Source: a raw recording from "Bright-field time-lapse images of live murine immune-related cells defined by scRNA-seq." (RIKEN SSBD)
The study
The depositors filmed single live mouse cells, isolated each with an automated cell picker, and assigned its type by single-cell RNA sequencing. One set covers three cell lines (T cell, leukemia, hematopoietic progenitor), the other primary blood CD4+ T, CD8+ T and B cells.

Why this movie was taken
It is one of many recordings linking a cell's bright-field appearance to its sequencing-defined type. This cell was typed as the leukemia line; the lines were apparently imaged as a mixture (inferred from the file name). There is no label or reporter: grey levels are optical contrast and depend on focus. One focal plane, Nikon Ti2-E, 20x objective; 30 frames, 1 min apart, 0 to 29 min. The field is a 32 x 32 µm crop, enlarged 4x (bicubic) to 0.08 µm per pixel, so fine detail is limited; contrast is fixed. The crop appears to be re-centred on the cell in each frame (inferred), so travel across the dish cannot be read. Any other cell in view is of unknown type. No treatment or control is recorded; medium, temperature and substrate are unknown.

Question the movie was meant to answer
What do the shape, outline and internal texture of this cell look like over 29 min, and do they change? It may be uneventful.

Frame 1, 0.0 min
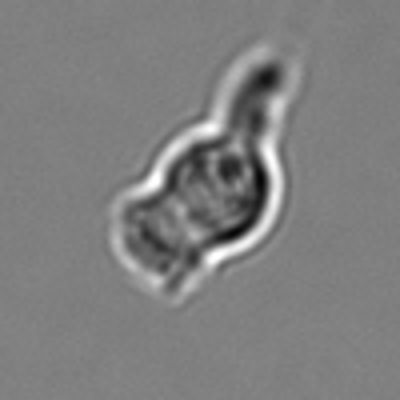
The subject is a single living mouse leukemia cell, its type assigned by sequencing. A white blood cell of this kind carries a large nucleus in a thin rim of cytoplasm, bounded by a contractile actin-myosin cortex. In other leukocytes, actin polymerisation pushes out a broad, thin front, while myosin squeezes the rear into a narrow tail, the uropod; without such polarity the cell rounds up. The movie asks, with no label or recorded treatment, how stable this cell's shape and texture are over 29 minutes.

The cell begins strongly polarised, stretched to about 20 µm. Its rounded body, roughly 8 to 9 µm across and probably holding the nucleus, has a strongly contrasted edge, as expected of its thickest part. From one end extends a narrow process about 6 µm long; from the other spreads a wide, fainter-edged lobe with a small spike at its corner, probably a thinner protrusion. This resembles a migrating leukocyte with lobe leading and tail trailing, but one frame cannot give direction. The lobe could also be a bleb or a small attached neighbour. A dark round body of about 2 µm near the tail's base could be a vacuole, granule or nucleolus; bright field cannot distinguish these.

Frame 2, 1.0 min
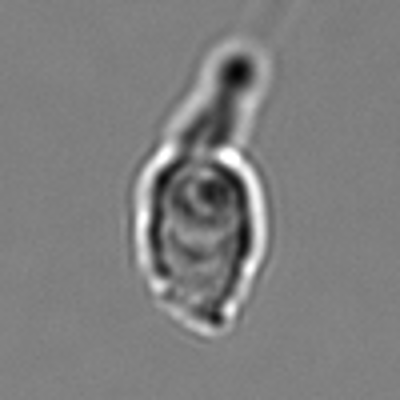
The cell stays polarised but remodels within a minute: the waist between body and lobe has gone, leaving one tapered body about 8 µm wide and 14 µm long. This continuity weakens the idea that the lobe was an attached neighbour. Overall length rises from about 20 to 22 µm, so the lobe did not simply withdraw. Against the fixed background texture the body's centre moves about 3 µm toward the lobe end while the tail tip moves only about 1 µm, so cytoplasm, and perhaps the nucleus, more likely moved into the lobe, as when amoeboid leukocytes advance. The lobe end remains thin-edged and angular, and the cell's long axis has swung by roughly 20 to 30°.

The opposite process now ends in a compact, dark knob on a slimmer stalk, with two strands meeting near its base. That resembles a uropod, probably shaped by actomyosin contraction. Faint lines beyond the knob could be retraction fibres, supporting a trailing end, but might be out-of-focus debris. The dark round body stays near the tail's base, so it is a persistent structure, while the curved internal bands may reflect nuclear folding or refocusing.

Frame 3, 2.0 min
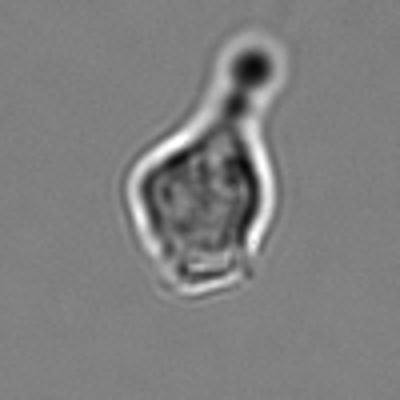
The cell keeps its polarity while drawing itself together: overall length falls by roughly 2 µm as the body broadens by about 1 µm, mostly on one flank. The two strands at the tail's base have merged into a single neck, and the body now tapers into it without a sharp shoulder. Rear actomyosin contraction probably gathers the tail and pushes its contents forward. The terminal knob looks larger, about 3 µm, with a second, smaller bead below it; this could be cytoplasm pooling in the uropod, or the tail lifting out of focus.

At the opposite end, the pointed corner has given way to a blunt, faint-edged lip about 5 µm wide, probably a remodelled actin-rich protrusion, though a shallow bleb is possible. The faint lines beyond the knob have nearly vanished, so retraction fibres remain unproven. The dark round body is no longer distinct and the curved bands have become mottled, so its persistence is less certain; nuclear rotation or refocusing could explain both.

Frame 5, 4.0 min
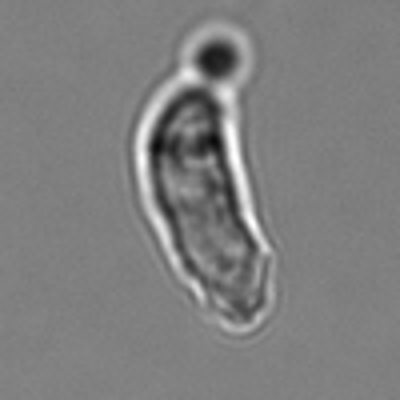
The cell abandons one front and rebuilds another within two minutes, while keeping its rear. At 3 min the blunt lip has gone and the body is spread across the tail axis, about 15 µm wide, with a smooth, thick-edged lobe on one flank and a ragged, thin-edged corner on the other. By 4 min the lobe has been drawn in and the body is a curved column about 19 µm long and 6 to 7 µm wide, its thin, angular tip on the ragged corner's side. Probably two protrusions competed and the one with stronger actin assembly won, while cortical contraction retracted the loser, as turning leukocytes often do.

The knob persists at the opposite end, now about 3 µm wide and against the body; its stalk and bead have disappeared, probably absorbed. This fits a shortening uropod, though an attached particle is possible. A new dark band crosses the rear of the body, perhaps a nuclear fold or constriction.

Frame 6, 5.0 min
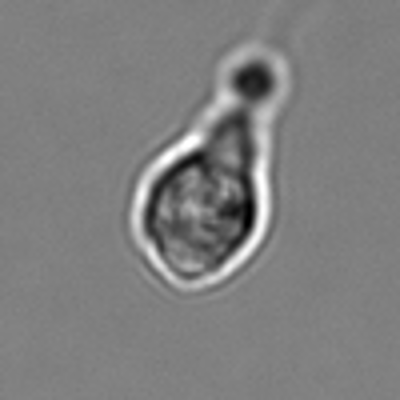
The cell collapses its newly built front and rounds up, yet keeps its tail. Within a minute the thin, angular tip has gone and the 19 µm column has become a body about 10 µm long and 8 to 9 µm wide. The opposite end is now blunt, with no thin protrusion in focus. Probably actin assembly at the front failed while cortical myosin tension pulled the cytoplasm together; loss of adhesion there could do the same.

The body now narrows toward the knob through a weakly contrasted cone, about 4 to 5 µm long and probably thin cytoplasm. A dark line at its base may mark the rear of the nucleus, too bulky to enter. This neck shows that the earlier loss of the stalk was not lasting absorption. The knob stays about 3 µm wide, so it is probably a tethered uropod tip, though a bound particle remains possible. Faint lines reappear beyond it, modestly favouring retraction fibres. The dark band has dispersed into mottling, so it was probably a transient fold.

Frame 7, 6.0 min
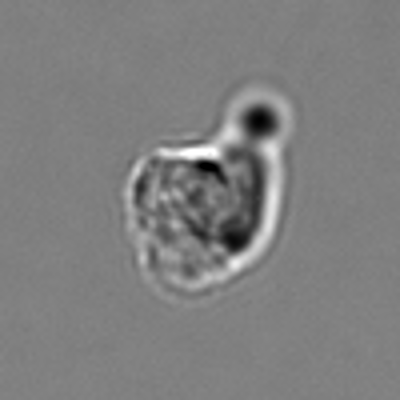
The cell lets its rear go and draws it in while the body spreads and shifts forward, so the rounding at 5 min was a pause in remodelling rather than a stable loss of polarity. Against the fixed background texture the knob, which had stayed within about 2 µm of its starting place for five minutes, advances about 5 µm, and the body's centre advances about 3 µm, away from the tail. The tail cone shortens to a stub, with the knob about 2 µm closer to the body's centre, while the body widens from about 8 to nearly 11 µm. Rear actomyosin contraction after a loss of adhesion probably pulled the tail in and pushed cytoplasm out of the neck, as the cortex relaxed or actin pushed outward elsewhere. The margin away from the knob is now weakly contrasted and slightly lobed, as expected of a flattening, thinner edge, though a focus shift could contribute.

Beside the tail, the body's edge has become straight and strongly contrasted, with a dark crescent beneath it, perhaps taut cortex or the nuclear edge. The knob, still nearly 3 µm wide, is smoother and rounder, as expected of a freed, recoiling uropod; a bound particle remains possible. The faint lines beyond it have gone again, leaving retraction fibres unproven.

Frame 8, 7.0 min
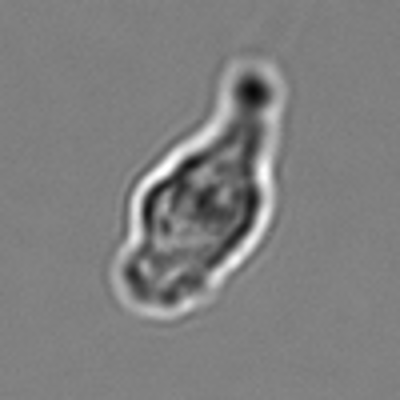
The cell re-polarises along its old axis by pushing forward from a held rear, going from a squat body to a spindle about 20 µm long within a minute. Against the fixed background texture the body's centre advances nearly 4 µm while the knob moves less than 1 µm, so the new length is gained at the front and the tail is drawn out behind it. The body narrows from nearly 11 to about 9 µm, and its flanks become evenly and strongly contrasted, as expected if cortical tension squeezed the sides and drove cytoplasm forward. At the front, a rounded lobe about 6 to 7 µm wide now bulges beyond a notch in one flank. Its thinner edge and dark internal patches suggest a new actin-rich protrusion, though a pressure-driven bleb is possible. The notch may mark a constriction ahead of the nucleus.

The knob ends up 2 to 3 µm farther from the body's centre. Dark strands run from the body into the neck and the knob merges with it, favouring a uropod over a bound particle. Very faint lines recur beyond the knob, as they did at 1 and 5 min when the tail was extended. With the rear now measurably stationary, this favours retraction fibres holding it as the cell pulls away. The dark crescent has gone, so it was transient.

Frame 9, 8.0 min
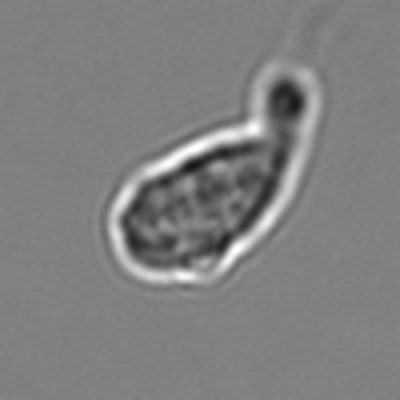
The cell moves forward bodily, taking its tail with it, as it folds its front lobe into a single smooth body. Against the fixed background texture, body and knob both advance between 6 and 7 µm along a path leading away from the tail, so the rear that held a minute earlier has let go; stage error could contribute to so large a step. The notch and the lobe's thin edge have gone, leaving an oval about 14 µm long and 8 µm wide with a firm, strongly contrasted margin. Cytoplasm, and perhaps the nucleus, probably flowed into the lobe while cortical tension smoothed the waist, much as at 1 min. A small pale bump on the front flank, about 2 µm wide, could be a bleb or a lobe remnant.

The tail now joins one corner of the body through a slimmer neck, with the knob no farther from the body's centre than before. The body has therefore turned against a tail that it is dragging, not one held in place. The paired lines beyond the knob are clearer, running about 8 µm outward to the edge of view, which strengthens the case for retraction fibres or a thin membrane tether trailing behind, though refocusing could also reveal them. Internal patches have dispersed into fine mottling.

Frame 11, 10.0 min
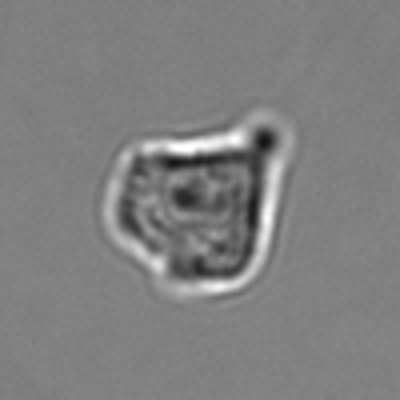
The cell draws its rear up behind it and spreads its front into a fan, exchanging a long axis for width. By 9 min the neck has shortened and the knob abuts the body, while a pale, thin rim about 1 to 2 µm wide borders the granular interior at the opposite end, probably a cytoplasmic protrusion ahead of the nucleus. Against the fixed background texture, body and knob advance about 3 µm by 9 min. By 10 min the body has almost stopped, and only the rear creeps forward by about 1 µm. The body is now about 11 µm across, with two taut flanks converging on the knob and a notch dividing the front, perhaps between competing lobes.

The knob's dark core narrows from nearly 3 to about 2 µm, as expected if rear contraction empties a uropod into the body; a rigid particle fits less well, though refocusing could contribute. The lines beyond it are clearest at 9 min, despite the shorter neck, then almost vanish. Tethers may have detached, but focus remains an alternative. A dark central body of about 2 µm ringed by arcs could be a nucleolus within the nucleus or an optical effect.

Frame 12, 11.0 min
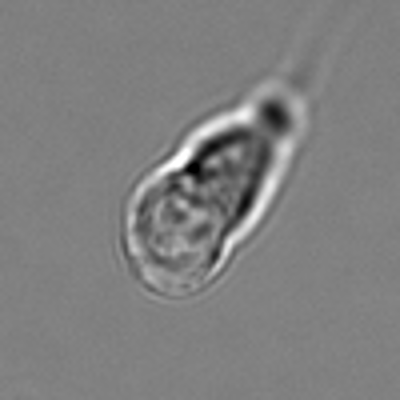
The cell resolves its broad, divided front into a single lobe and re-polarises along the tail axis. In a minute it lengthens by about 3 µm, to 18 to 19 µm, and narrows from about 11 to 7 or 8 µm. The new front is rounded, with a faint edge and a pale cap 1 to 2 µm deep, probably cytoplasm ahead of the nucleus. Actin-driven spreading or a pressure-driven bleb could make this shape. Indentations on both flanks form an oblique waist about 6 µm wide behind the lobe, probably a contractile ring or the old front's shoulder. The granular, rounded interior now inside the lobe suggests that the nucleus is passing through, although its boundary is unresolved. Against the fixed background texture the cell as a whole advances only about 1 µm, so this is mainly a change of shape.

The paired lines beyond the knob return, now traceable for at least 6 µm, so their loss at 10 min was probably defocus rather than detachment. They run back through the place the knob occupied at 9 min, as a retraction fibre left by the rear would. The knob's core stays about 2 µm across, so it has not visibly refilled.

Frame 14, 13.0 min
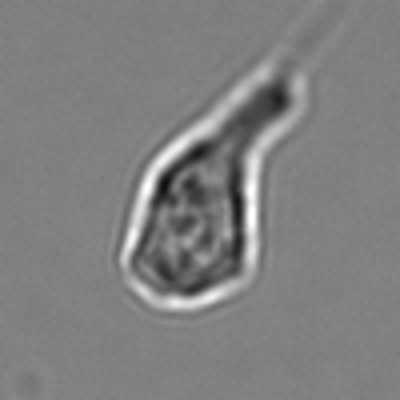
The cell pulls its bulk forward from a rear that stays put, drawing out a new tail behind it. By 12 min the oblique waist has gone. The granular body is rounded and sits at the front, and the region behind it has collapsed into an even-textured tail about 6 µm long and 3 to 4 µm wide. Against the fixed background texture the body's centre advances about 4 µm by 12 min and another 1 µm by 13 min, while the knob creeps about 1 µm in all. Probably the nucleus completed its move into the front lobe, leaving a column of cytoplasm too narrow for it, which rear actomyosin may keep squeezed. The knob forms this column's end, which strongly favours a uropod over a bound particle.

The front is less settled. The pale cap has been lost and a small, faint-edged bulge shows on one flank at 12 min. By 13 min that has gone too, leaving a blunt, two-cornered front with a firm, strongly contrasted edge, so no thin protrusion is evident. Overall length rises to about 20 µm. The lines beyond the knob dim, then return, again suggesting persistent fibres with changing focus.

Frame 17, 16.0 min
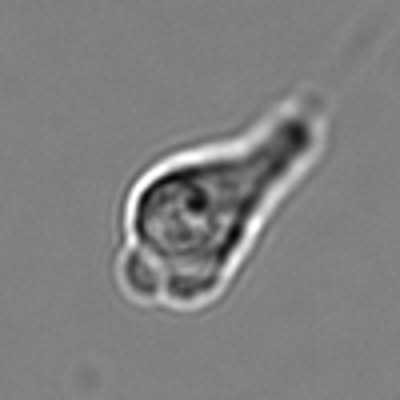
The cell runs through a full front cycle in three minutes: it rounds its body, spreads a thin fan, then replaces the fan with two smooth lobes. At 14 min the body is nearly circular, with a firm edge and a tail about 5 µm long, as expected when cortical tension outcompetes protrusion; its centre slips back about 2 µm against the fixed background texture. By 15 min the front is a faint-edged fan about 11 µm wide, probably driven by actin. Body and knob both advance about 3 µm, and the tail has shortened to little more than the knob, so the rear has been released and gathered in.

By 16 min the fan has narrowed to lobes about 3 and 5 µm wide, separated by a cleft. The body moves on by another 3 µm or so, with the knob nearly still, so the tail draws out again. The lobes' rounded, smooth margins suggest pressure-driven blebs, though remnants of a split fan are possible. Behind them lies a granular disc about 6 µm across, probably the nucleus. Its dark spot resembles that at 14 min and may be a nucleolus or fold.

The paired lines persist throughout, now extending about 9 µm, with a faint bead beyond the knob. They lie within about 1 µm of the knob's places since 9 min, as a retraction fibre left along the path would; the pair may be the two edges of one defocused fibre.

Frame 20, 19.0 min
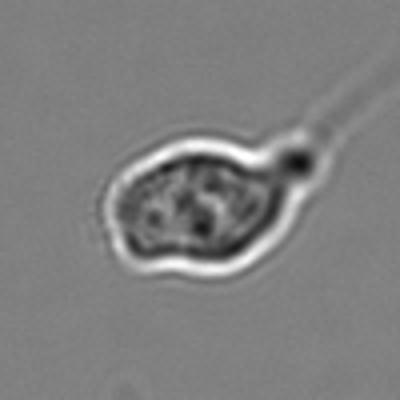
The cell turns its front about 30° while its rear first holds and then lets go, passing through another cycle of rounding and re-extension. At 17 min the two front lobes have gone and the body is nearly round, behind a tail pinched into a compartment about 4 µm long plus the knob. Cortical tension probably pulled the lobes in while ring-like contractions segmented the tail; such quick recovery fits blebs. By 18 min the body is a smooth ellipse about 13 µm long, extending along a new heading with no thin protrusion. Against the fixed background texture the cell gains no ground over these two minutes; body and knob each slip back by 1 to 2 µm. By 19 min the knob has advanced about 4 µm, drawing the tail in, and the body about 2 µm; one flank is indented.

The trailing line turns only about 8°, much less than the body. This fits a cell that pivots ahead of a fibre laid down earlier. At 18 min a dark thread runs between the paired lines, favouring one defocused fibre.

A dark spot recurs inside the body, sharpest near the rear at 18 min. It is probably a persistent nucleolus, granule or vacuole rather than a transient fold, its contrast varying with depth.

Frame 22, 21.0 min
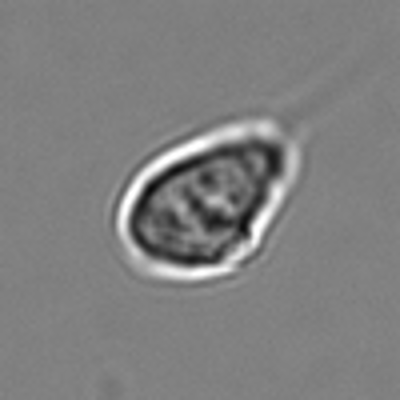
The cell absorbs its tail knob into the body, rounds up, then lengthens again in line with its trailing fibre. At 20 min it is compact, about 12 µm long including the tail corner, and the knob has faded to a grey tip on a cone. By 21 min the body is a teardrop about 14 µm long, and its rear is a blunt, dark-edged cap with no separate knob. Rear contraction probably emptied the uropod into the body, which argues further against a bound particle, though defocus may blur the tip and earlier losses reversed.

No broad front forms. Instead, a tiny bump breaks the front edge at 20 min and disappears, then a faint double-edged bulge 2 to 3 µm wide appears on one rear flank. Such brief, scattered bumps fit small blebs from a pressurised cortex better than a sustained actin-driven front.

Against the fixed background texture the rear moves less than 1 µm over these two minutes. The body's centre slips back about 2 µm toward it, then returns by about 1 µm. The rear is therefore held while the front gains nothing, and the trailing line dims, then is faintly visible again. The central dark spot persists within a more banded interior.

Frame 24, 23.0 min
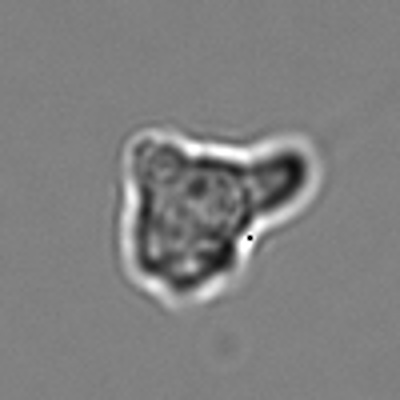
The cell breaks into a run, then rebuilds its tail and splits its front between two corners. The background texture and a smudge outside the cell both shift tailward by about 5 µm per minute, so the cell is travelling front-first at about that speed. Its rear advances about 5 µm in the first minute and 3 to 4 µm in the second, so it has let go of its earlier hold. At 22 min the body is a smooth ellipse about 15 µm long with a blunt, dark-edged rear and only a tiny front-flank bump, so it moves with no broad, thin front in focus. Pressure-driven flow or a thin protrusion out of focus could each explain this.

By 23 min it spreads about 12 µm across the tail axis. One corner has a weak edge and ring-like texture, possibly a thin protrusion; the other is blunter and firm-edged. Competing actin-driven fronts, or blebs, are possible.

A new tail, about 4 to 5 µm long, is drawn out as the rear lags behind the body. A rounded granular region sits just ahead of its neck, apparently the nucleus too bulky to enter, and the dark spot persists within it. The nearly invisible lines beyond the rear are therefore trailing fibres rather than an anchor holding the cell.

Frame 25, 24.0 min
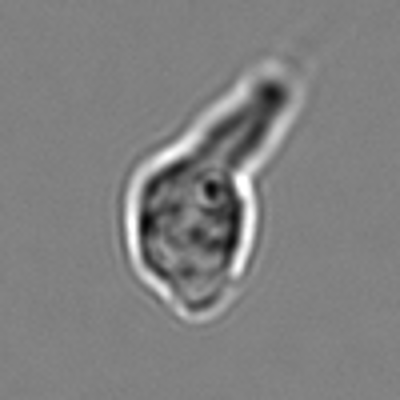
The cell resolves its two-cornered front in favour of one corner and surges that way, stretching into a spindle about 19 to 20 µm long. Against the fixed background texture the body's centre advances about 11 µm in the minute, toward the blunter corner, while the knob follows by only about 5 µm; stage error could add to both, but not to the stretch between them. The weak-edged corner that I suggested might be protruding has been drawn in. The blunter one now carries a faint-edged lobe about 4 to 5 µm wide, probably new actin-driven cytoplasm, though a bleb is possible. The body narrows to about 8 to 9 µm between strongly contrasted flanks, as expected of a cell under cortical tension.

The tail lengthens from about 4 to 5 µm to nearly 8 µm as the rear lags, swings about 35° into line with the new front, and regains its dark knob, so the uropod reforms after being absorbed. Faint paired lines reappear beyond it, again fitting trailing fibres.

The dark spot, now crisp within a pale ring, lies just ahead of the neck. This modestly favours a refractile granule or vacuole over a nucleolus, though focus could sharpen either. The outside smudge is hidden because the cell has moved over its position.

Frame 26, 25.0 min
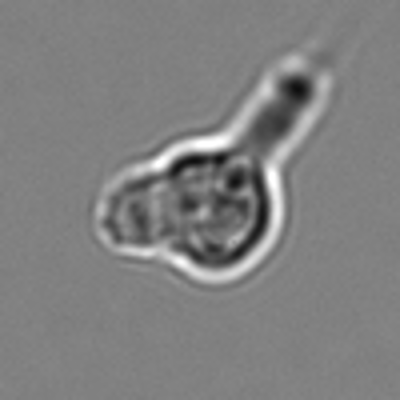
The cell drops the front that had just won and sends a larger one out of the other flank, while its rear keeps its heading. The small lobe of 24 min has been drawn into a rounded rear body about 8 µm across, with a thick, strongly contrasted margin. A new lobe, roughly 5 µm long and wide, projects about 90° away, so the choice between corners at 24 min was short-lived. Its fainter edge and fine internal banding suggest thinner cytoplasm driven by actin, though a large bleb is possible. Shallow notches on both flanks mark its base, with the coarser granular region, probably the nucleus, still behind them.

The tail remains about 7 to 8 µm long and barely turns, as expected if a polarised uropod persists while fronts compete. Its paired inner strands have given way to even grey, perhaps through refilling or defocus, and fibres still trail beyond the knob. The ringed dark spot stays ahead of the neck, so it is a stable body, still unidentified.

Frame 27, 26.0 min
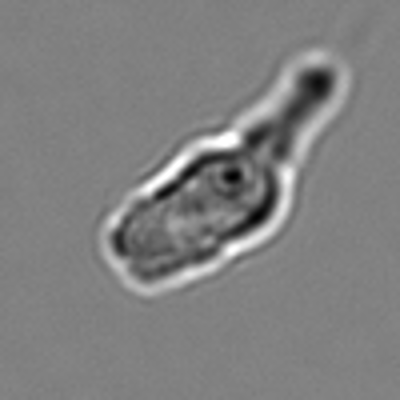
The cell converts its side lobe into a full-width front and straightens into one long axis. The notches behind the lobe have gone, leaving a column about 14 to 15 µm long and 6 to 7 µm wide, so cytoplasm, and perhaps part of the nucleus, has probably flowed into the lobe while cortical tension narrowed the rear body. This time the new lobe is kept. The front swings about 35° toward the tail's line, while the tail turns only slightly. A thin, pale ledge about 1 to 2 µm wide borders one front flank, perhaps fresh actin-driven cytoplasm.

Overall length rises from about 20 to 22 µm. The tail stays about 8 µm long, but its stalk thins and two dark strands flank a pale gap at its base, probably as contraction empties it. The dark spot remains ahead of the neck, now crisp within concentric rings. Those look like diffraction around a compact refractile body, favouring a granule or vacuole over a nucleolus, though its identity stays open.

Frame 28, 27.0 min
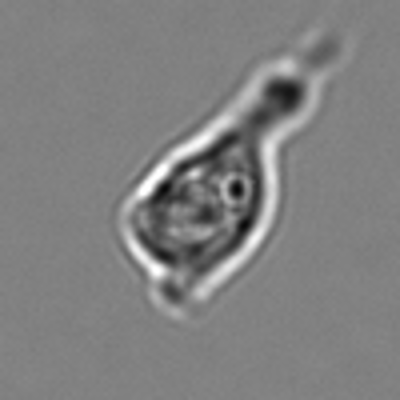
The cell withdraws its front toward a rear that stays put, pulling its long column back into a compact teardrop. It shortens from about 22 to 20 µm while the body widens from 6–7 to about 9 µm. Against the fixed background texture the front and the body's centre retreat by 3 to 4 µm, but the knob moves less than 1 µm. The knob's approach to the body's centre, by 2 to 3 µm, is therefore the body coming back, not the tail being drawn in. Probably front adhesion or actin assembly failed and cortical tension pulled the cytoplasm back toward the held rear, where the two strands at the tail's base have merged into a tapered neck.

A faint bead, about 2–3 µm long, now lies beyond the knob along the trailing fibre. With the rear stationary it is unlikely to have just been left behind. Membrane could have gathered on the fibre, or an existing bead could have come into focus; detachment is not shown.

The front kept at 26 min did not last as a broad lobe, and its pale ledge has gone. A faint-edged bump about 2 µm wide now protrudes near the new tip, either a bleb or a small actin-driven start. The dark spot persists, its brighter ring further favouring a refractile granule or vacuole.

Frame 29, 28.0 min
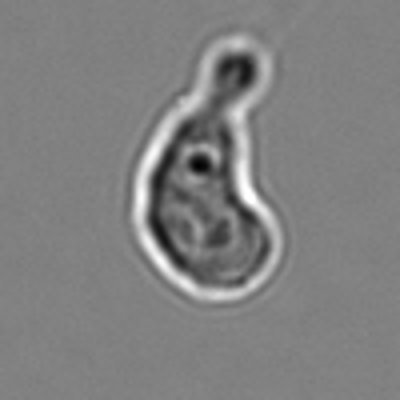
The cell absorbs its small bump into a smooth, swollen front, bends into a bean and moves forward again. Against the fixed background texture the body's centre advances about 5 µm and the knob, held since 24 min, follows by 3 to 4 µm. The body stays about 9 µm wide at the front, but its rear half has narrowed to roughly 6 to 7 µm behind a concave flank. Rear contraction probably squeezed cytoplasm, and perhaps the nucleus, forward; asymmetric cortical tension or new expansion on the bulging side could bend the cell. The front is firm-edged, with no thin lamella in focus, so this looks more pressure-filled than actin-fanned.

The tail survives as a short neck and 3 µm knob and swings about 20°. The trailing fibre is barely visible along its old line. A bead left in place on that fibre would now lie just outside the view, so its absence does not show reabsorption.

The dark spot stays 4 to 5 µm from the neck, now midway between the flanks. It lies behind a granular region holding two grey patches. If that region is the nucleus, the spot is more likely a cytoplasmic vacuole or granule than a nucleolus, though overlap in depth remains possible.

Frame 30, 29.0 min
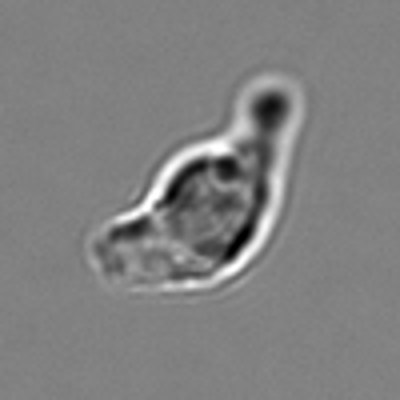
The cell reverses its bend, throws out a new front and moves off with its rear, ending the movie mid-turn. The swollen tip of 28 min has been drawn back, and a lobe about 5 to 6 µm long and wide now projects from the opposite flank, turning the front by roughly 90 to 100° while end-to-end length stays near 20 µm. The lobe's faint, ragged tip suggests actin-driven cytoplasm rather than a smooth bleb, with the firm flank on the outside of the turn probably under cortical tension. Against the fixed background texture, body and knob both advance 11 to 12 µm in the minute, so the rear has let go; stage error could contribute.

A granular disc about 6 µm across, probably the nucleus, sits behind the lobe with a pale arc between them, so cytoplasm seems to lead. The dark spot now lies between disc and tail, about 2 µm nearer the knob, further favouring a cytoplasmic vacuole or granule.

The tail swings less than 20° and keeps its knob. No fibre is visible, as might follow if it detached, though defocus would look the same. Over 29 min, then, this cell replaces its fronts within minutes around a far more persistent rear, and travels about 50 µm front-first in bursts.

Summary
This leukemia cell migrates like an amoeboid leukocyte, building short-lived fronts opposite a long-lived rear. At 0 min it is about 20 µm long, with a broad lobe at one end and a narrow, knob-tipped tail at the other. Measured against the fixed background texture, it reshapes in place for 5 min, then travels about 50 µm front-first, in bursts and pauses. It rounds up at 5 to 6 min, re-elongates at 7 min, and widens with a divided front at 10 min. At 12 to 13 min its granular bulk, probably including the nucleus, lies ahead of a newly drawn-out tail. Fans and smooth lobes alternate from 14 to 17 min. The knob is absorbed at 20 to 21 min and a tail reforms by 23 to 24 min. Two more large side lobes appear at 25 and 29 min, each turning the front by about 90°.

The rear alternates between holding and letting go. It is nearly still at 0 to 5, 10 to 14, 16 to 18, 20 to 21 and 24 to 27 min, and advances about 3 to 12 µm per minute in between, as at 6, 8, 15, 19, 22 and 29 min. The tail draws out when the body advances from a held rear.

Actin assembly probably drives the ragged or fan-shaped fronts, pressure the smoother blebs, and actomyosin contraction the rounding and rear release. None of these was measured. The uropod remains the best reading of the tail, because its neck and knob exchange shape with the body and it trails the movement.

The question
The movie answers partly. It clearly shows that shape and outline change repeatedly within minutes: compare the compact cell at 6 min, the tapered cell at 13 min, the spindle at 24 min and the bent cell at 29 min. The edge alternates between firm, strongly contrasted flanks and fainter, lobed margins, and the movie is not uneventful. Texture stays granular and mottled but keeps rearranging. A dark spot is distinct near the tail's base at 0, 24 and 29 min, but less so at 6 and 13 min. Texture is the weaker answer, since focus and nuclear movement cannot be separated. One cell cannot show whether these traits typify the line.

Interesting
1. The rear outlasts its fronts and moves in steps, holding while the front advances or retreats and then catching up. A persistent rear contractile domain with intermittent adhesion may do this. T cells whose uropod is destabilised by microtubule loss turn often and move by blebbing (PMC2808253). I am confident of the pattern, less so of the cause. The largest single steps, at 8, 24 and 29 min, could include stage error. Test: image myosin and ezrin reporters with an adhesion-footprint assay, then inhibit ROCK or myosin II.

2. Paired lines, clear at 13 min, recur beyond the tail, with a bead at 16 and 27 min. From 9 to 18 min they lie within about 2 µm of places the knob had recently occupied, so they are probably retraction fibres, or one defocused fibre, left along the path. Confidence is fairly high for a trailing structure and low for its composition. Test: membrane dye, focal stacks and uncropped stage coordinates, with adhesive and non-adhesive substrates.

3. The dark spot is ringed at 24 min and lies between the granular disc and tail at 29 min, suggesting a refractile vacuole or granule behind the nucleus. In migrating dendritic cells lysosomes move to the uropod and raise myosin II activity there (PMC8184920), but one spot cannot show that here. Confidence is low to moderate, because continuity between sightings is unproven. Test: DNA, lysosome and lipid dyes with three-dimensional imaging.

